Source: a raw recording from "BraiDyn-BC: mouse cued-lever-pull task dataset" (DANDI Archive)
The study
The collection links cortex-wide activity to movement and behavioural change while 25 water-restricted, head-fixed mice learn, over 15 sessions, to pull a lever after a tone for water. Mice were also imaged at rest and, under anaesthesia, during sensory stimulation.

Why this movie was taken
Awake resting-state recording after training day 1, mouse satiated; the lever is free, with no tones or rewards. Female VGluT1-Cre::Ai162 mouse VG1-GC#66, 134 days old. Wide-field imaging through intact skull of GCaMP6s in excitatory neurons (population signal, not single cells). Olfactory bulbs top, visual cortex bottom, left hemisphere left. Left panel: blue-excited fluorescence, fixed contrast. Right: blue minus violet dF/F (reduces blood-flow signals; some remain on vessels), relative to each pixel's 25th percentile in this clip, black -5.2% to white +31.5%. Clip 0-59.4 s, 199 frames, each averaging 9 raw frames (about 0.3 s), so faster changes are blurred. Scale not recorded. Pulls include 4.2-4.5, 14.1-14.8, 15.5-15.8, 19.5-20.2, 32.6-33.2, 41.1-41.4 and 55.5-57.4 s, plus shorter ones; no licks. Load-sensor movement is highest in the 2 s bins from 4, 14, 32 and 56 s.

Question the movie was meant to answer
How does activity across dorsal cortex vary at rest, and does it relate to spontaneous lever pulls and body movement?

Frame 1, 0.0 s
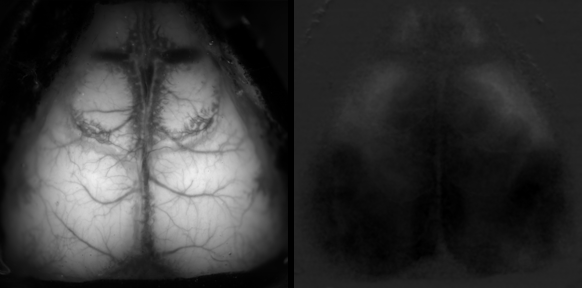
The dorsal cortex of this awake, head-fixed mouse is seen through intact skull, with both hemispheres flanking the midline sinus and the olfactory bulbs in front. Excitatory neurons carry GCaMP6s, which brightens when spiking and synaptic input raise calcium. Each pixel pools many cell bodies, dendrites and axons, weighted toward upper layers, and the sensor's slow decay outlasts the spikes. In other mice, thalamic input, long-range corticocortical and callosal connections and arousal-linked neuromodulators coordinate these areas, and even small spontaneous movements recruit much of the cortex. With the mouse satiated and no tones or rewards, the recording asks how much of this activity arises internally and how much accompanies voluntary pulls and body movement.

At the start, the cortex is mostly quiet but not uniformly so. Posterior and lateral areas, probably visual and lateral somatosensory cortex, sit below their own 25th percentile, as does tissue beside the posterior midline. A frontolateral band in both hemispheres, probably lateral motor and adjoining orofacial sensory cortex, is modestly raised, slightly more on the right, and the bulbs are faintly raised. This near-symmetry fits shared bilateral drive, perhaps from small facial movements or the tail of an earlier event. The vessel-lined midline signal may be residual haemodynamics.

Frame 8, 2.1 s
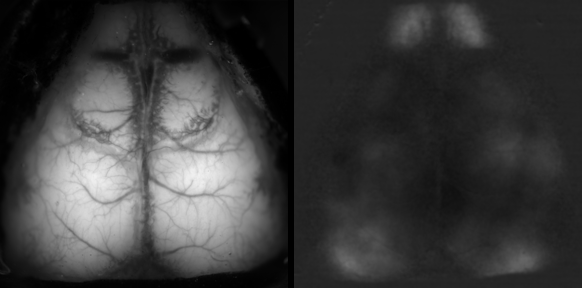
Spontaneous activity now moves between cortical networks while the lever is still: no pull of any length is recorded before 2.4 s, so these shifts are not pull responses, though facial or postural movement could contribute. The frontolateral band strengthens at 0.3-0.6 s and then fades, while probable visual cortex activates in two bouts. Paired posterior patches appear by 0.3 s and largely subside by 0.6 s. The right patch returns by 0.9 s, with the left catching up by 1.5-1.8 s. Matching patches suggest shared thalamic drive or callosal coupling. With no stimulus given, internal waves or eye movements are plausible causes.

The olfactory bulbs follow a different course, rising together by 0.6 s and staying high. VGluT1-expressing mitral and tufted cells probably supply this signal, perhaps during sniffing, with individual breaths blurred together.

Probable lateral somatosensory cortex rises briefly on both sides at 0.6 s, is low again by 1.2 s, and then recovers modestly on the right by 2.1 s, so the areas are not following one global arousal signal.

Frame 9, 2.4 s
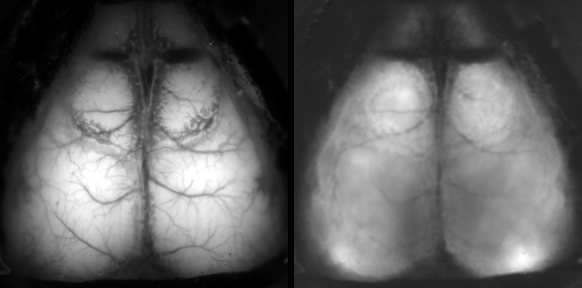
Excitatory neurons across nearly the whole dorsal cortex now activate together, replacing the shifting patches with a cortex-wide burst. Within one averaged frame (about 0.3 s), both hemispheres rise to about 15% above baseline, so the site of origin and any spread are unresolved. The frontal cortex, probably secondary motor, and the already active posterolateral visual patches are strongest, while the posterior medial cortex, probably retrosplenial, rises least.

The olfactory bulbs, already falling, keep dropping as the cortex rises, and tissue outside the cortex barely changes, which argues against a lamp fluctuation. Raw fluorescence also brightens, and the jump is too fast and large for blood flow alone.

A momentary lever pull is recorded at 2.4 s, in this same frame, although body load is below average here. The burst may therefore accompany a small twitch or flinch with abrupt arousal; in other mice, whisking bouts come with subtle whole-body twitches (PMC13326863). It could also be an interictal-like discharge that itself jerks the limb. Such events occur in some GCaMP6 lines, but usually favour anterolateral cortex and seldom reach visual cortex (PMC5604087). Within 0.3 s, neither order nor cause can be settled.

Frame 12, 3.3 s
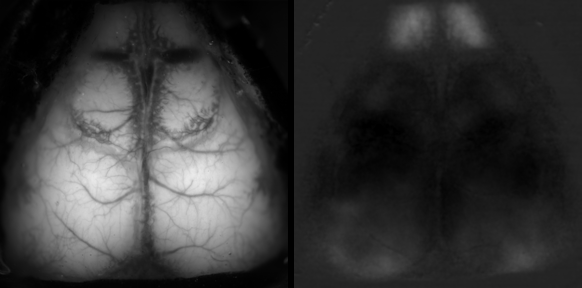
The cortex-wide burst now shuts down and gives way to a trough. Frontal cortex fades first, by 2.7 s, while probable visual cortex stays strong and its active territory widens in both hemispheres. By 3.0 s most areas have collapsed, and by 3.3 s sensorimotor cortex lies below its reference level, with only weak visual patches remaining. So rapid a fall with this slow sensor implies that firing dropped abruptly, probably through recruited inhibition, adaptation or withdrawn thalamic drive. A delayed blood-flow response, imperfectly corrected, could deepen the trough.

This brevity weakens sustained arousal as the explanation, while the visual lag argues against a perfectly uniform discharge. A brief twitch, internal wave or interictal-like event remains possible.

The olfactory bulbs recover from 2.7 s and stay high, so their circuits are not caught in the cortical trough. Motor cortex is low about 0.9 s before the listed pull, showing no sustained build-up toward it yet.

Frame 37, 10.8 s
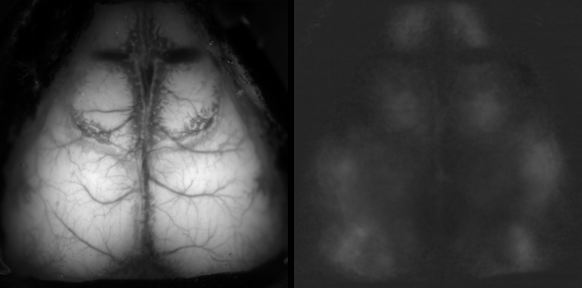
Movement now recruits a patterned sensorimotor sequence rather than the earlier cortex-wide burst. As the pull begins at 4.2 s, in the bin of second-highest body movement, the frontolateral band (probably lateral motor and orofacial cortex) rises abruptly on both sides out of the trough while limb and visual cortex stay low. By 4.5 s paired central patches (probably limb somatosensory cortex) join, medial frontal cortex being weaker, especially on the left; by 5.1 s the frontolateral band has faded and limb patches peak with visual and posterolateral cortex. That order fits a motor or orofacial command followed by body feedback and arousal, though sampling cannot prove it. The bilateral symmetry suggests posture, both limbs and face, not just the pulling paw.

By 5.7 s the frontolateral band is below reference, limb patches persist, and the olfactory bulbs reach a peak, probably with sniffing. A momentary pull at 6.6 s brings almost no cortical response. By 7.2 s most cortex is quiet, and bright vessels indicate residual haemodynamics.

Without a listed pull, weaker activity returns: visual-dominated, stronger on the left, at 8.4 s, then paired frontal, lateral and visual patches by 10.8 s. The bulbs dip below reference at 9.6 s and recover; at 8.4 s bulbs and cortex are raised together, so they are not strictly opposed.

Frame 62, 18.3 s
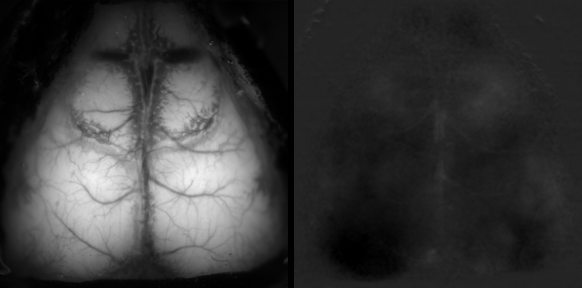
The cortex passes from a resting network into two broad events tied to lever pulls. At 12.0 s the frontolateral band, visual patches and paired strips beside the posterior midline, probably retrosplenial, are active while central limb cortex stays low, perhaps a default-mode-like state. At 13.2 s, with a momentary pull at 13.3 s, a similar set returns more broadly and by 13.5 s nearly all cortex is active (about 10%), weaker than the 2.4 s burst.

The event does not collapse but narrows onto limb cortex, already stronger on the left at 13.5-13.8 s, before the 14.1 s pull, and still left-biased at 14.4 s. The task lever is pulled with the right forelimb, so crossed pathways could explain the bias. As the next pull begins, at 15.6 s, frontolateral and visual cortex surge on both sides together with the rest of the cortex; by 15.9 s visual cortex dominates, perhaps reflecting arousal or eye movements.

By 17.1 s cortex has fallen, lowest in right lateral cortex; by 17.4 s visual cortex forms the deepest trough, persisting on the left at 18.3 s, suggesting local suppression or residual haemodynamics. The bulbs, near reference at 12.0-13.2 s, rise around both pulls and outlast the cortical fall, probably through sniffing.

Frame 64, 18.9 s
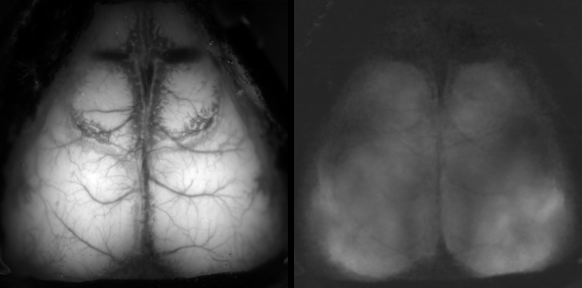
Excitatory neurons leave the trough in a second strong cortex-wide burst, this time with a visible regional lead. At 18.6 s, posterolateral cortex activates on both sides, much more strongly on the right (probably auditory or lateral association cortex, perhaps with posterior barrel cortex), with fainter left limb and frontal patches, while visual cortex is still below reference. By 18.9 s nearly all cortex has risen together, strongest in the right posterolateral and bilateral visual areas; anterolateral somatosensory cortex lags, especially on the right.

The leading patch could ignite wider recruitment through corticocortical and callosal links, or simply respond first to a shared thalamic or arousal drive. An incidental sound or whisker movement is possible.

Unlike the burst at 2.4 s, which appeared all at once and was frontal-weighted, this one begins posteriorly, so the events are not identical discharges, though interictal-like activity is not excluded. The lever has not yet moved: the next recorded pulls are at 19.2 and 19.5 s. Cortical recruitment therefore begins before the measured limb movement, although earlier whisker, face or postural movement is not recorded. The olfactory bulbs stay near reference, outside the burst.

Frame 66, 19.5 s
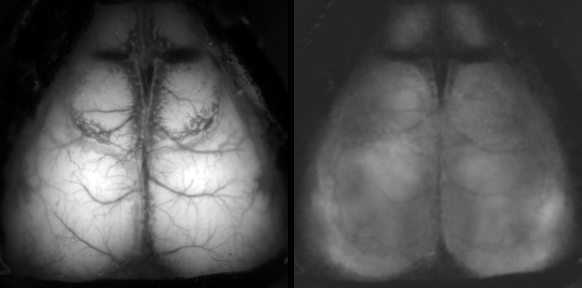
Excitatory neurons across both hemispheres reach the burst's peak together at 19.2 s, as a momentary lever pull is recorded, and the lagging anterolateral areas have joined. Activity is strongest in left frontal and limb sensorimotor cortex and along both posterolateral margins, and weaker in probable retrosplenial and frontolateral cortex. At its peak this burst therefore covers nearly the same territory as the one at 2.4 s, despite its posterior onset.

By 19.5 s, as a longer pull begins, most cortex has dropped sharply, probably through recruited inhibition or falling shared drive. Limb patches remain, larger and stronger on the left, as at 14.4 s. With a lever pulled by the right forelimb, that bias fits crossed sensorimotor drive from the working paw. Because recruitment starts before the 19.2 s deflection and peaks with it, motor preparation, an arousal jerk, or an interictal-like discharge that moves the limb all remain possible.

The olfactory bulbs rise faintly at 19.2 s and further as cortex falls, suggesting sniffing that accompanies the action rather than participation in the burst.

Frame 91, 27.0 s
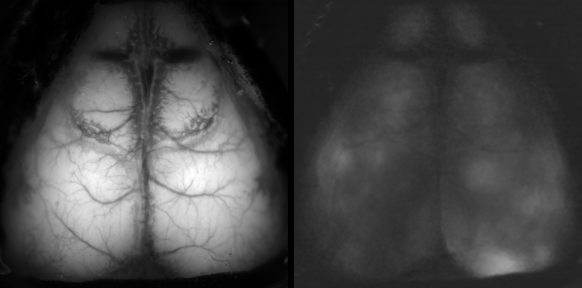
After the pull, the cortex passes from a movement-linked state into weaker, shifting resting activity. At 20.7 s, about half a second after the lever pull ends, frontal cortex is deeply suppressed while limb patches and parts of visual cortex stay near or slightly above reference. Continuing body feedback could sustain them, although slow sensor decay also contributes. The olfactory bulbs are very active, then fall below reference by 24.0 s, consistent with sniffing around the action giving way to calmer breathing.

The frontolateral band recovers briefly at 21.6 s. A momentary pull at 22.8 s brings only weak, diffuse activity led by limb cortex. At 24.0 s, with no pull, visual cortex on both sides activates with retrosplenial and frontal cortex while limb cortex stays low; it then hands over to the frontolateral band, strongest at 25.2 s, and paired retrosplenial strips by 25.8 s, much like 12.0 s. No pull is recorded between 22.8 and 28.0 s, so this sequence favours an internal network over motor preparation.

At 27.0 s the hemispheres diverge: right posterior visual cortex is strongest, with a right limb patch and left lateral somatosensory patches. Local or lateralised inputs probably outweigh shared drive here; small unlisted movements remain possible.

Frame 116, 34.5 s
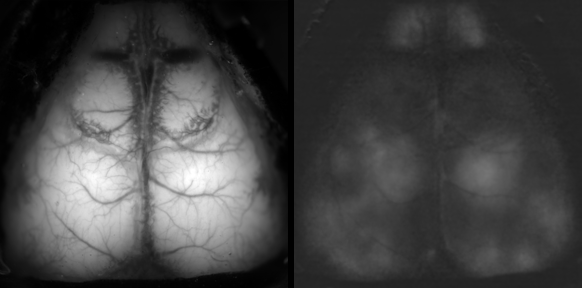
A third strong cortex-wide burst begins at 27.9 s in frontal, limb and lateral cortex, with a brief lever pull at 28.0-28.1 s, and by 28.2 s has spread or switched to posterolateral and visual cortex, then strongest. Limb cortex is fully recruited (about 14%, close to the cortical mean). Body load is below average, so a small jerk, brief arousal or an interictal-like discharge that moves the lever fits better than a large movement. By 29.4 s most cortex lies far below reference, with raw fluorescence also dimmer; as before, recruited inhibition or withdrawn drive, perhaps with residual haemodynamics, could explain the trough.

Cortex partly recovers by 30.0 s. At 32.1 s, half a second before the pull, it shows only weak patches and the bulbs are suppressed. During the pull, frontal and lateral somatosensory cortex rise first (32.7 s), then limb patches, left stronger (33.0 s); visual cortex joins strongly at 33.3 s as the bulbs climb. This again suggests action followed by body feedback and arousal. Limb patches fade by 33.9 s and return after a momentary pull at 34.2 s, now stronger on the right at 34.5 s, perhaps through posture adjustment or the other limb.

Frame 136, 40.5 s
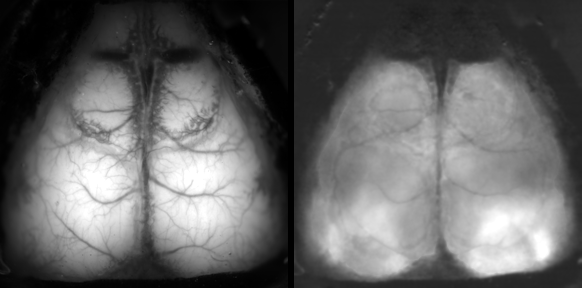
Excitatory activity swings from a movement-linked pattern, through an anterior event and a trough, into a fourth strong cortex-wide burst. At 35.1-35.4 s paired limb patches and visual cortex strengthen while medial frontal cortex is low and the bulbs stay high. The left limb patch now has the brighter core, so between pulls limb asymmetry changes within a second and is a poor guide to which paw is moving.

By 36.6 s frontal and lateral sensorimotor cortex activate bilaterally without a recorded pull while visual cortex stays near reference, so large synchronous events can be regional. By 37.5 s cortex and bulbs are low, probably from recruited inhibition or withdrawn drive. Weak frontal and retrosplenial activity at 38.4 s largely fades by 39.6 s.

Both hemispheres start to rise in the frame at 40.2 s, which contains a momentary pull at 40.4 s, and at 40.5 s are strongly active, most intensely in right posterolateral visual areas, without the bulbs. All four strong bursts so far have come with a very brief lever movement, rather than at a fixed lead before longer pulls. A shared arousal jerk or an interictal-like discharge that moves the limb would explain this better than preparation for the longer pull at 41.1 s.

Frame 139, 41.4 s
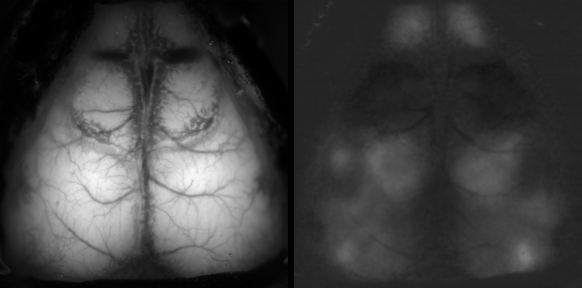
Excitatory activity breaks out of the cortex-wide burst into a movement-linked limb pattern. Firing falls across both hemispheres by 40.8 s, before the listed pull, and by 41.1 s, as the pull begins, frontal and retrosplenial cortex have lost most of their signal. The paired limb patches, probably limb somatosensory cortex, fade only slightly between 41.1 and 41.4 s while frontal cortex reaches or drops below reference. That selective persistence suggests continuing drive from the limbs and body, not just slow GCaMP6s decay. A small left lateral patch, probably orofacial or whisker cortex, brightens late in the pull and a right posterolateral visual focus holds steady, so some input is new or sustained.

The low frontal signal suggests that recruited inhibition or withdrawn drive outweighs any motor command there, though imperfect blood-flow correction may deepen it. The olfactory bulbs rise from 40.8 s and strongly by 41.4 s, again consistent with sniffing. The sequence of momentary pull, burst, longer pull and limb persistence repeats that around 19.2-19.5 s, but with nearly balanced limb patches, so a right-forelimb pull does not always leave a left bias.

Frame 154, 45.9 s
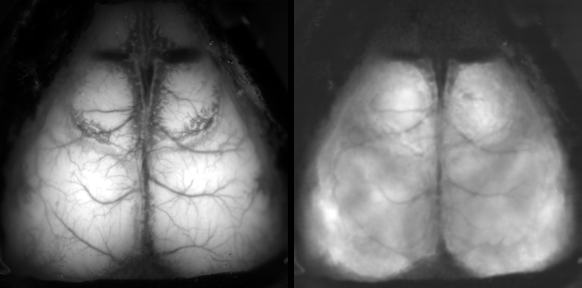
Excitatory neurons fall into a post-movement trough, then fire two cortex-wide bursts only about 1.5 s apart. By 42.0 s, after the pull, nearly all cortex lies far below reference, while the olfactory bulbs stay raised. Recruited inhibition or withdrawn drive remains likely, perhaps deepened by imperfect blood-flow correction. A momentary pull at 42.5 s brings only modest frontal and lateral activity while visual cortex is low, so brief lever movement does not always come with a burst. Visual cortex sinks further by 43.5 s; recovery is uneven by 43.8 s, when the bulbs are suppressed, suggesting reduced sniffing.

At 44.4 s visual, posterolateral, retrosplenial and limb cortex burst together while anterolateral cortex is weak. Most of this signal is gone by 45.0 s, yet at 45.6 s frontal cortex leads a second rise, and by 45.9 s the whole cortex is active, strongest in frontal cortex and the left posterolateral margin. The changed pattern argues against one fixed focus, and the short gap shows that a deep trough need not follow each burst.

No pull accompanies the first burst, but a momentary one is recorded at 45.8 s with the second. Body movement is among the lowest in the clip, so large movement is not required. Shifting internal synchrony, brief arousal or interictal-like discharges, sometimes with a small limb jerk, remain possible.

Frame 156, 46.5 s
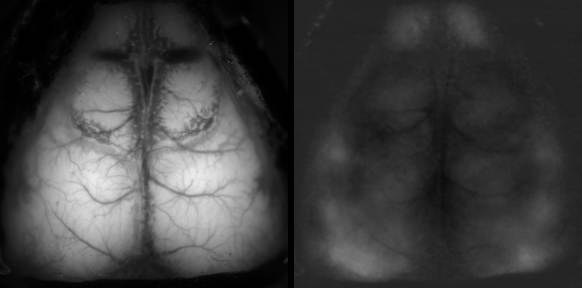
Excitatory neurons shut down the latest cortex-wide burst within about 0.6 s. Most of the signal is lost by 46.2 s, and by 46.5 s frontal and limb cortex are near reference, with retrosplenial cortex and tissue along the posterior midline at or below it. Raw fluorescence dims as well. Recruited inhibition or withdrawn shared drive again fits so quick a fall, which has not yet become the deep, widespread trough seen at 42.0 s.

Visual cortex outlasts the rest, more broadly on the left, with small paired lateral patches, probably whisker or orofacial cortex. These may be continuing local input or slower decay. No strong limb patches remain, unlike at 19.5 and 41.1 s. Those bursts ran into longer pulls, whereas this one came with only a momentary lever movement and little body load, which supports the idea that limb persistence reflects sustained movement rather than burst decay.

The olfactory bulbs, near reference during the burst, rise from 46.2 s, about 0.4 s after the brief pull. With so little movement, their rise need not accompany a sustained lever action; sniffing or an arousal change following the burst is possible.

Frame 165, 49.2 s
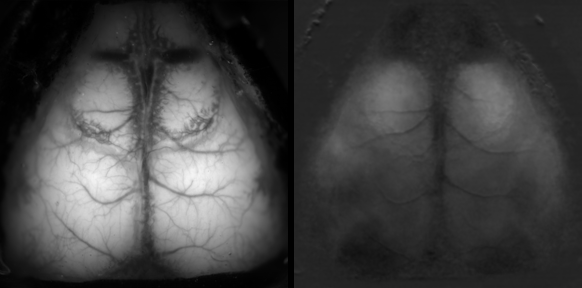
Excitatory activity now switches between regions instead of engaging the whole cortex. The earlier shutdown does become a deep trough, but a selective one: by 47.4 s frontal and limb cortex are far below reference while visual cortex remains active. Local excitatory drive probably outweighs recruited inhibition there, though imperfect blood-flow correction may exaggerate the contrast.

Recovery is also regional. At 48.0 s weak frontolateral and right visual activity returns around still-low limb cortex. Within about 0.3 s visual cortex fires as strongly as in any burst (about 27%) on both sides, with paired retrosplenial strips, then loses much of its signal by 48.6 s. No pull is recorded then, but a slight jolt of the tissue hints at an unlogged movement; an eye movement, shared thalamic drive or an internal event could synchronise the two sides. By 49.2 s visual cortex is below reference and frontal cortex rises bilaterally, with a momentary pull at 49.4 s near the end of this frame, so motor or arousal drive could contribute. Limb cortex is only weakly raised, so a simple wave sweeping forward seems less likely than switching between long-range networks.

The bulbs fade by 47.4 s and end below reference, perhaps with reduced sniffing.

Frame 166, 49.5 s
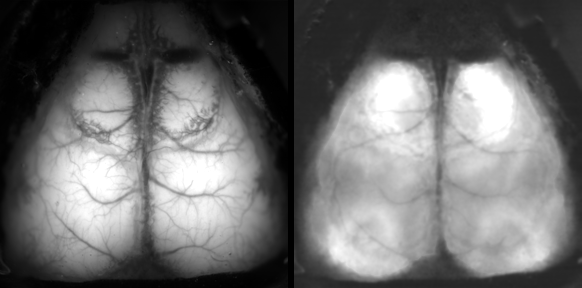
Excitatory neurons fire a seventh strong cortex-wide burst, the largest in the clip so far, and this one has a frontal lead. Bilateral frontal cortex, already moderately active at 49.2 s, now reaches the top of the display range. Visual cortex jumps from below reference to strong activity along both posterolateral margins within one averaged frame. Limb, lateral somatosensory and retrosplenial cortex also rise well above reference, but less.

The two strongest territories are far apart with weaker cortex between them, so long-range corticocortical links or shared thalamic or arousal drive fit better than slow spread through neighbouring tissue, although sampling could hide a fast wave. With the posterolateral lead at 18.6 s, this suggests that no single site starts every burst; variable interictal-like discharges remain possible.

A momentary pull is recorded at 49.4 s, about 0.1 s before this frame, while body load is low. Six of the seven strong bursts now coincide with such brief lever movements, far more than chance timing would give. A common arousal jerk could produce both, or the discharge itself could twitch the limb; reafference alone is a weaker explanation because frontal cortex is already rising in the frame containing the pull. The olfactory bulbs stay near reference.

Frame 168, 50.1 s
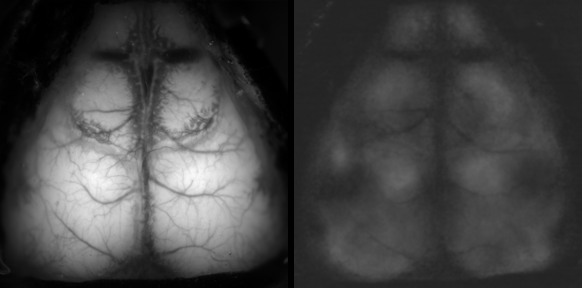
Excitatory neurons shut down the frontal-led burst within about 0.6 s, but a movement-like limb pattern remains. Frontal and visual cortex lose most of their signal by 50.1 s, when only modest activity is left there and probable lateral somatosensory cortex and the midline are nearer reference. Recruited inhibition or withdrawn shared drive again fits, and no deep trough has formed yet.

The paired limb patches, scarcely distinct at the peak, fade less than frontal cortex and are now among the most active areas. A small left lateral patch, probably whisker or orofacial cortex, also stands out, as at 41.4 s. The momentary pull at 49.4 s makes limb and facial feedback or a posture adjustment plausible, although slow GCaMP6s decay contributes and body load stays below average. The 45.8 s pull was as brief yet left no strong limb patches at 46.5 s, so the limb aftermath varies from burst to burst.

The olfactory bulbs begin rising at 49.8 s and rise further by 50.1 s, repeating the earlier pattern as bursts end, probably with sniffing or altered arousal.

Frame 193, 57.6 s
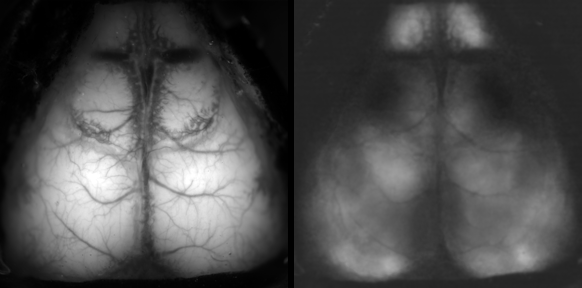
Excitatory neurons pass from a post-burst trough, through a brief anterior event, into a sustained movement network during the longest pull. By 51.0-51.3 s nearly all cortex is far below reference, so the frontal-led burst does end in a deep trough. The small left lateral patch stays less suppressed, favouring local input there. At 52.5 s lateral, probably whisker, cortex is active on both sides while visual cortex is low.

At 53.1-53.4 s, with a momentary pull at 53.2 s, the frontolateral band and frontal cortex rise on both sides; limb cortex follows by 53.7 s as the band fades. This repeats the order at 4.2-4.5 s without a cortex-wide burst.

At 55.2 s, 0.3 s before the longest pull, limb and visual cortex are low and the bulbs are suppressed. No motor build-up is visible yet. By 56.4 s limb patches (stronger on the left, opposite the right forelimb that works this lever), visual and lateral cortex are strongly active. Most of this persists at 57.6 s, just after release, and far outlasts a burst, so ongoing limb and body feedback plus arousal is likely; body movement is the highest in the clip. Retrosplenial and frontolateral cortex are low, so pulls recruit that band inconsistently. The bulbs climb to their strongest, probably with vigorous sniffing.

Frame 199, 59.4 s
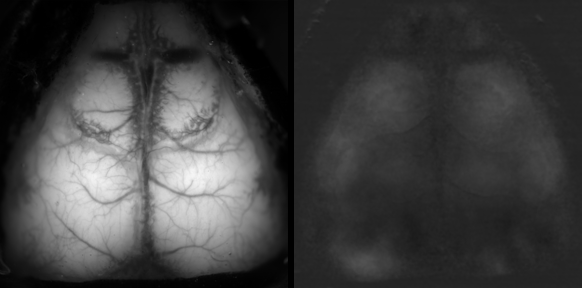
The movement network winds down area by area after the lever is released, rather than collapsing like the cortex-wide bursts. Limb cortex stays active through 58.2 s, about 0.8 s after the pull, then fades by 58.8 s, so body feedback or posture adjustment probably continues briefly. Visual cortex instead strengthens, especially on the left, peaking around 58.2-58.5 s and falling sharply only by 59.1 s. That late rise cannot be GCaMP6s decay; eye movement or lingering arousal is plausible. The olfactory bulbs decline gradually to about reference by 59.4 s, consistent with calming sniffing.

At 59.4 s frontolateral and lateral cortex activate modestly on both sides, while posterior medial cortex is near reference and only a left visual remnant persists. The return of this band once the limb patches fade resembles earlier resting patterns. No deep trough has formed before the clip ends. Across the clip, longer pulls usually coincide with limb and visual activity, often with bulb activity, whereas six of the seven strong cortex-wide bursts coincide with momentary lever movements and little body load; only the one at 44.4 s has no recorded pull.

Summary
Excitatory neurons across dorsal cortex, pooled as GCaMP6s signal, switch among three kinds of state. In quiet periods, paired frontolateral, visual and retrosplenial patches come and go (0-2.1, 12.0, 24.0-25.8 s). Their symmetry suggests callosal links or shared thalamic drive.

Seven strong cortex-wide bursts interrupt this (2.4, 18.9-19.2, 28.2, 40.5, 44.4, 45.9 and 49.5 s), averaging 14-21% over cortex; two broad events near 10% occur at 13.5 and 15.6 s. The strong bursts lose most signal within about 0.6-0.9 s, often followed by a trough, probably through recruited inhibition or withdrawn drive. Six of the seven coincide, within a frame, with a momentary lever pull.

Around longer pulls, a third pattern often appears: paired limb patches with visual cortex, while frontal cortex is lower, sometimes preceded by a frontolateral flash (4.2 s). During the longest pull this network holds from 56.4 s, then fades area by area. The olfactory bulbs follow their own course, usually rising around pulls and after several bursts, probably with sniffing.

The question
Largely answered for timing, not cause. Resting activity varies by region within fractions of a second, from local patches to cortex-wide bursts and troughs (2.4-3.3, 18.3-19.5, 48.3-50.1 s). It relates to movement in two ways. Longer pulls bring limb and visual activity (14.4, 33.0-33.3, 41.1-41.4, 56.4-57.6 s); across 2 s bins, limb and bulb activity follow body load (rank correlations about 0.5 and 0.6), while medial frontal activity does not. Bursts instead accompany very brief lever movements with little body load. Mean cortical signal at the twelve brief pulls (10.7%) exceeds that at every other time-shift of those pulls (average 4.1%). The link is not obligatory: brief pulls at 6.6, 22.8, 34.2, 42.5 and 53.2 s came without bursts, and the 44.4 s burst came without a pull. The longest pull had no build-up 0.3 s before it, whereas the 18.6-18.9 s recruitment preceded lever movement. Facial movement, 0.3 s averaging and residual blood-flow signals prevent separating cause, command and feedback.

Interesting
1. Bursts and brief lever movements share their timing, yet bursts start differently: right posterolateral cortex leads at 18.6 s, frontal cortex at 27.9 and 49.2 s. Either arousal jerks drive both, or interictal-like discharges twitch the limb. Another resting mouse of this genotype has similarly brief bursts without pulls and with little body load, so lever movement is not required. Interictal-like events in other GCaMP6 lines seldom involve visual cortex and showed no obvious behaviour (PMC5604087), so the match is incomplete. I am confident in the coincidence, not its cause. Full-rate imaging with local field potentials, limb EMG, pupil video and mice without GCaMP6 would test it.

2. The olfactory bulbs often rise as cortex falls (19.5-20.7, 40.8-41.4, 46.2-46.5 s), yet both were raised at 8.4 s. Sniffing or arousal may change as bursts end. The timing is moderately secure, the mechanism speculative. Nasal airflow recording, with naris occlusion, would test it.

3. Visual cortex strengthens after the last pull (58.2-58.5 s) while limb cortex fades, and fires alone with retrosplenial cortex at 48.3 s, so slow decay of one shared signal cannot explain it. Eye movement or lingering arousal could. I am confident of these events, not their generality. Eye tracking and recording in darkness, averaged over many pulls, would test it.

